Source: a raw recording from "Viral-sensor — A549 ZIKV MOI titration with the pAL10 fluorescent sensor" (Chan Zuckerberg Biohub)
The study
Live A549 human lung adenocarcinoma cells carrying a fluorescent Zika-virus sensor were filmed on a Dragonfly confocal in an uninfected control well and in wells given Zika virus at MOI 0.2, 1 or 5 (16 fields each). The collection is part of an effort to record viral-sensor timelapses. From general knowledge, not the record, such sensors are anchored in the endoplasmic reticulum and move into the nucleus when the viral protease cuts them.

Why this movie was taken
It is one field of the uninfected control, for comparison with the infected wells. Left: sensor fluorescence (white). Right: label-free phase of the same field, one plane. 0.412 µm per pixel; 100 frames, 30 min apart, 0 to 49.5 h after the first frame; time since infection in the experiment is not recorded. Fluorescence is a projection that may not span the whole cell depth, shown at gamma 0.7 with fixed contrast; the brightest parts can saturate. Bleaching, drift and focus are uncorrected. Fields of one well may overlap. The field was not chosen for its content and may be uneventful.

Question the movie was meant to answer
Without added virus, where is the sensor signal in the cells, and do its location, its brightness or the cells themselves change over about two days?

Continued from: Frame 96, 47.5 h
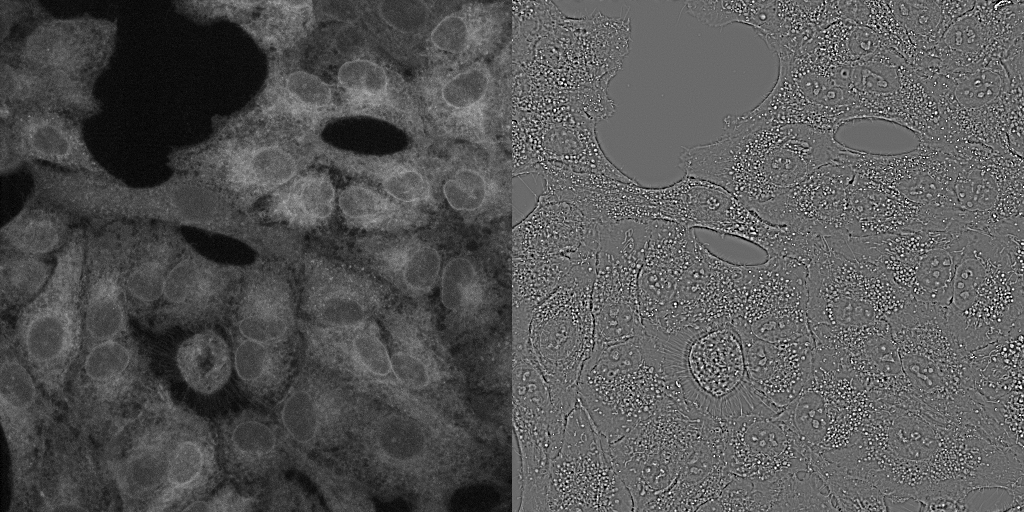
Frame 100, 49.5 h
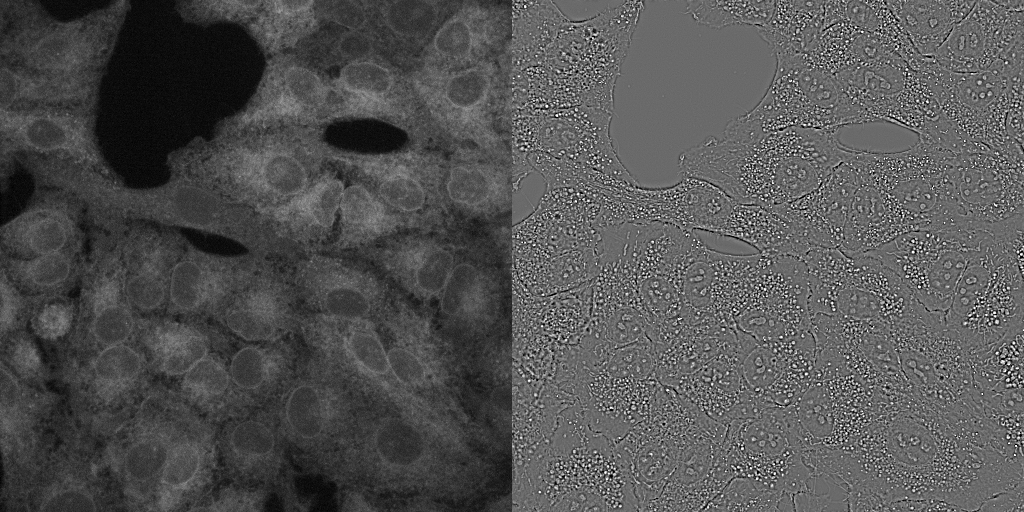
The uninfected sheet ends the movie still dividing, with the sensor still in an ER-like pattern. The cell rounded on radial fibres at 47.5 h is two bodies by 48.0 h; they respread into the space it vacated and have nuclear rims by 49.0 h. A left-side cell, elongated with a crisp rim at 48.0 h, surrounds an irregular dark centre with sensor at 48.5 h and is two small bodies by 49.0 h. Envelope breakdown and division of the cell body thus fit within about an hour. These last daughters remain too compact to judge, but the 47.5 h left-edge pair has regained rims.

The slit between cells narrows, while the large gap stays open and one side of it straightens, probably under actomyosin tension. Sensor puncta are now sparse, so most of the signal is mesh and rim again. The sensor is about a seventh dimmer at 49.5 h than at 48.0 h; focus, illumination or bleaching could explain so quick a dip. Over two days, shape, division and passing puncta change local brightness and nuclear haze, but no nucleus convincingly fills with sensor, as expected without viral protease.

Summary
Uninfected A549 cells carry a sensor whose pattern fits the endoplasmic reticulum (ER): a nuclear rim continuous with a grainy mesh. In a comparable reporter, viral protease cuts the ER anchor and the signal enters the nucleus, which mock-infected cells do not show [PMC9640912]. From 0 h, loose islands spread, migrate and divide into a nearly continuous sheet. Divisions occur throughout: at least six by 6.5 h, others at 10.5–12, 15.5–17.5, 26–31 and 35.5–36 h, then a burst from 38.5 to 49 h. Dividing cells usually contract onto retraction fibres while sensor surrounds a dark centre, probably chromosomes excluding ER. Daughters regain rims within a few hours, some within about one. Between 12 and 23 h one migrating daughter reverses direction, leaves its island, rests on the right island's tip cell and joins the upper cells. Bright sensor puncta appear in many cells from about 13 h, peak near 18–24 h and are sparse again by 48 h. Islands bridge by 34 h; most gaps narrow or close, although a large one remains at 49.5 h. No nucleus convincingly fills with sensor.

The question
The movie answers location clearly for this field: outside mitosis, the sensor stays in an ER-like mesh with nuclear rims, plus passing cytoplasmic puncta. In seven nuclei sampled at each end, the interior was 0.6 to 1.0 times as bright as nearby cytoplasm at both 0 and 49.5 h. In one field of the MOI 5 well, by contrast, filled nuclei appear from about 13 h of filming, most of them at least three times as bright as their cytoplasm by 29.5 h. The sensor can therefore respond, and these controls lack that response. Haze in young or crowded nuclei is probably overlying ER, but a little free reporter cannot be excluded. The cells clearly change, from islands to a dividing sheet.

Brightness is answered only partly. Some contracted cells brighten briefly. The typical signal within cells falls by about a third over the movie and by about a quarter in a second control field. Short dips late in the movie tend to coincide in the two fields, so illumination or focus probably contributes; bleaching, thinning and expression cannot be separated. There is no ER marker, and fields of one well are not independent replicates.

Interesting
1. Sensor puncta rise from 4–5 per 1,000 µm² of cell to about 12 at 18–24 h, then fall back to about 4. A second control field and the MOI 5 field show the same rise and fall, peaking somewhat later, so virus is not needed. Puncta tend to coincide with refractile granules in phase. Lysosomal or autophagic delivery of sensor after the medium change or as cells crowd is a guess; the rise is fairly certain. LAMP1 and LC3 labels, a lysosomal inhibitor, and timed medium changes would test it.

2. Refractile granules in phase are dense in patches at 0 h, sparser by about 21–24 h, and about half as dense again by 48 h; a second control field shows the late rise too. Crowding or medium ageing may promote lipid droplets or lamellar bodies. A549 cells gain lipid and multilamellar bodies in long culture, but over one to three weeks [PMC5085087]. The late increase is fairly certain, apart from focus effects; identity is not. Lipid dye and ABCA3 staining at fixed density would test this.

3. The oval gap opened wider by a division shrinks from about 1,000 to 340 µm² between 41 and 44 h, then holds at 300–400 µm² until 49.5 h, while the large gap, cut by the field edge, keeps shrinking slowly. A contractile edge balanced by tension in the sheet, or crowding that slows migration, may hold the small gap open; confidence is low. Myosin imaging, laser cutting of the edge and Rho-kinase inhibition would help distinguish these.

